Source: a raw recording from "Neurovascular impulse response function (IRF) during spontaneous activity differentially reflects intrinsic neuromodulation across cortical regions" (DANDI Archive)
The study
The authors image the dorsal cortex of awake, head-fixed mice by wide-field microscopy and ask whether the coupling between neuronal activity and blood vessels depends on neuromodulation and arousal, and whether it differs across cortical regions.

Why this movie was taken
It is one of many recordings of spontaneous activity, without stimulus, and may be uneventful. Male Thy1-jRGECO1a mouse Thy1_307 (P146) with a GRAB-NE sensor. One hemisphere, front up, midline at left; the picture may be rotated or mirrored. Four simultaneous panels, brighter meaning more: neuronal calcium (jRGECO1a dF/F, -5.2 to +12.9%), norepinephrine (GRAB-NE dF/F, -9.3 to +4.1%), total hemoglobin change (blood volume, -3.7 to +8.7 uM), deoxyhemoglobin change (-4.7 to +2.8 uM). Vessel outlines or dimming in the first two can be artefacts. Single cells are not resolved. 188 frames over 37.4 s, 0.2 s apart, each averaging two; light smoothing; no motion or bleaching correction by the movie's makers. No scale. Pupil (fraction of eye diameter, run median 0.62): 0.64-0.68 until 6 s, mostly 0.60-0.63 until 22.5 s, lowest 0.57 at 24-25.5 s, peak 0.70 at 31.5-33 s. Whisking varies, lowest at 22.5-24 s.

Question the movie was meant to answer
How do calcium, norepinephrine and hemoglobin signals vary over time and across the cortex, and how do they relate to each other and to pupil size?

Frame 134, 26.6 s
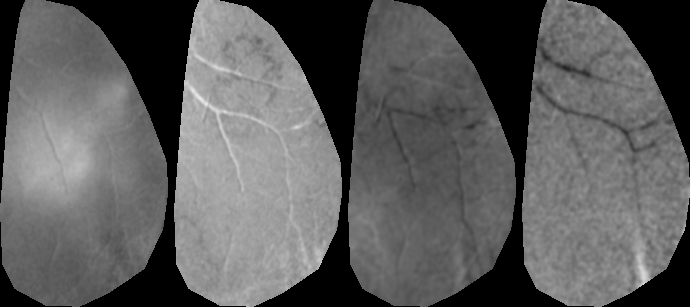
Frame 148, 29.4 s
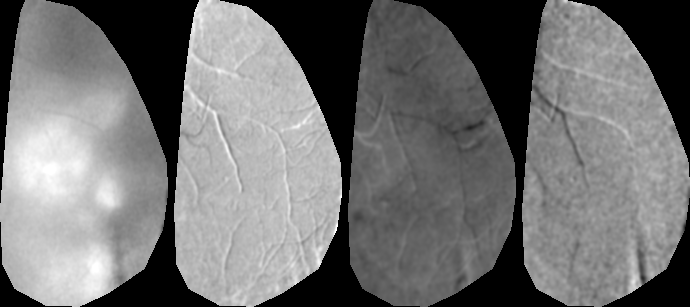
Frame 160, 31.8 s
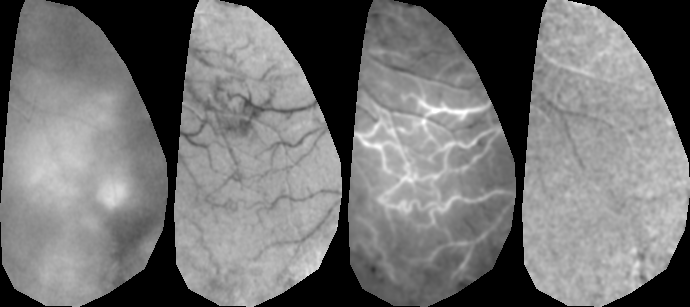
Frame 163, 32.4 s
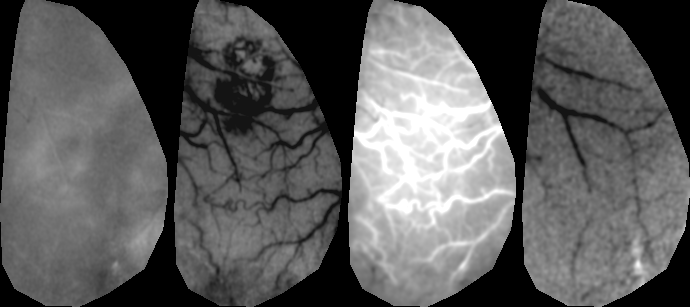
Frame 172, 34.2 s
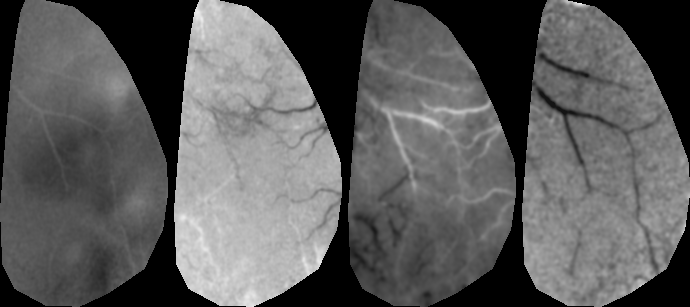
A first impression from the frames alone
The strongest firing coincides with vascular decline, then gets a late, outsized dilation. Seen: the 27.6 s filling has faded by 29.4-29.8 s, just when calcium is among the strongest and widest of the movie; the network refills from 30.2-30.8 s and peaks near 32.6 s, when calcium is close to baseline. The intense 4.2 s burst was followed by filling after about 1 s, much smaller than the later surge. Peak-to-peak delay is therefore nearly 3 s in the late event against about 1 s earlier. Inference: sustained firing may add up over seconds, the previous dilation may leave a short undershoot, or the dilating pupil, movement or blood pressure may add drive. A single fixed response function would struggle with both events.

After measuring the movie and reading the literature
Late blood surge was mostly hemisphere-wide
In one event in one mouse, blood volume seemed to answer a burst of brain activity too late and too strongly; the part specific to central cortex came at its normal time, though perhaps stronger than before, and most of the excess was a rise across the whole imaged hemisphere whose cause is untested.

Arterioles usually widen about a second after nearby neurons fire. Here firing seemed strongest while blood volume was falling, and a very large dilation peaked three seconds after the calcium maximum.

What cannot be tested comes first. The cause of the large dilation is unknown: movement, respiration and blood pressure are not in the movie, pupil and whisking are coarse, and the norepinephrine signal mirrors hemoglobin. It happened once, in one of six clips.

The sequence is real. The contrast with the first burst is weaker than described: that burst also peaked during a blood-volume trough and was as long. The later trough follows a calcium dip by 0.8 s. "Firing during vascular decline" is therefore mostly ordinary delay acting on closely spaced bursts.

As the reader suspected, one fixed linear kernel does not reproduce the raw peak, whether trained earlier in the clip, on another run, or with the event included. The failure has structure. A first peak at 31.0 s is mainly central; a second, at 32.6 s, is everywhere, including frontal cortex. After subtracting front from central cortex, a kernel from the other run predicts the time and shape (r 0.97, R2 0.92). The central-specific response was not late.

Whether it was outsized is unsettled. With front as reference its gain was about 1.4 times that of the first burst; with lateral cortex it was not higher. The kernel trained earlier in this clip falls a third short. Across movies the subtraction raised held-out correlation in six of six, but explained variance in only four, and other reference regions failed in some.

Could the movie's making produce this? Display clipping whitened 35% of central blood-volume pixels at 32.6 s, so the peak is a lower bound and central minus front is biased down there. Medians and never-clipped pixels keep the result (R2 0.91 and 0.83). Subtraction removes anything shared, including shared neuronal effects and optical crosstalk, so "shared" does not mean "non-neuronal". Region averages hide single vessels. The clip was drawn from the half of the run where pupil varied most, so the event may be unrepresentative. The authors' hemoglobin correction is not checked here. Smoothing and pairing of frames are too slight to create a surge of 2-3 s (inference).

Additive local and global blood signals are known in awake mice, nearest PMC4922613, with PMC9235295, and the dataset's abstract already says the kernel fails in high arousal. What is left is a clear single case: regional timing kept, a hemisphere-wide surge on top, cause open.

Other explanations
1. Supralinear adding-up or a change of regional gain. For: gain about 1.4 times higher in the late burst with front as reference, and the 28 s burst is also high (1.45-1.60). Against: not with lateral as reference, the first burst was as long, and it would not explain a 5.4 uM rise in frontal cortex. As the main cause about 12%; as a contributor, cannot tell.
2. Undershoot of the previous dilation as the cause of the delay. Against: the trough matches a calcium dip 0.8 s earlier and the regional peak is on time. About 4%.
3. Pupil-linked arousal or whisking. For: pupil peaks at 0.70 at 31.5-33 s. Against: 0.68 at 3-4.5 s with no surge; kernels of pupil, whisking and calcium reach at most 1.9 of 5.4 uM with the event included. Traces are 1.5 s means, so this is a weak test.
4. Norepinephrine change. The sensor falls to -6.3% but mirrors HbT at zero lag (r -0.87). Residual after linear HbT/HbR removal is 0.97 in burst 1, 0.60 at 28.6-31.6 s and -0.25 at 31.8-34 s: the direction fits vasoconstriction in burst 1, but it is weak and not clean. Cannot tell.
5. Body movement, respiration, blood pressure: plausible drivers, not in the movie, not testable here.
6. Motion, clipping or optical artefact as the source of the surge: about 3%.

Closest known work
Nearest: PMC4922613 (opened). In awake mouse visual cortex, hemodynamic activity is the sum of a local stimulus-driven part and a larger global part that correlates with pupil (pupil kernel explains 14% of variance). Same: additive local and global parts. Left as new: measured calcium during spontaneous activity, and one extreme event in which the regional timing is predicted by a kernel from another run while the shared part is not predicted by calcium or pupil. This is a single case.
PMC9235295 (opened): filtered firing predicts blood flow; residuals are shared across the slice and put down to brain movement and global vascular effects. Differs: electrodes and ultrasound.
PMC7758068 (opened): arousal state changes HbT strongly; longer whisking bouts give larger HbT. Differs: sleep and whisking categories.
PMC8802326 (opened): review; movement, respiration and arousal cause large hemodynamic changes.
PMC10592480 (opened): wide-field calcium and HbT in awake mice, consistent with linear convolution; consistency of the HRF across regions not fully evaluated.

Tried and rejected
- Linear kernels on raw HbT (three ridge strengths, three training sets, five regions): fail on amplitude and usually timing.
- Pupil and whisking kernels for front HbT: fail, at coarse resolution.
- NE as regressor: not usable, hemoglobin contamination.
- My own claim that the regional response has its normal size: withdrawn, depends on the reference region.
- My own claim of a fixed kernel generalising to all movies: narrowed to 4 of 6 by R2.
- Lateral-minus-front and posterior-minus-front: weak here.
- A longer late burst: rejected.
- Strong bursts generally followed by a surge: no, 1 of 24 examined bursts, though some of these were small.
- Not run: body movement, respiration, blood pressure, full-rate pupil, unclipped data, whole 10-minute runs (not available here).

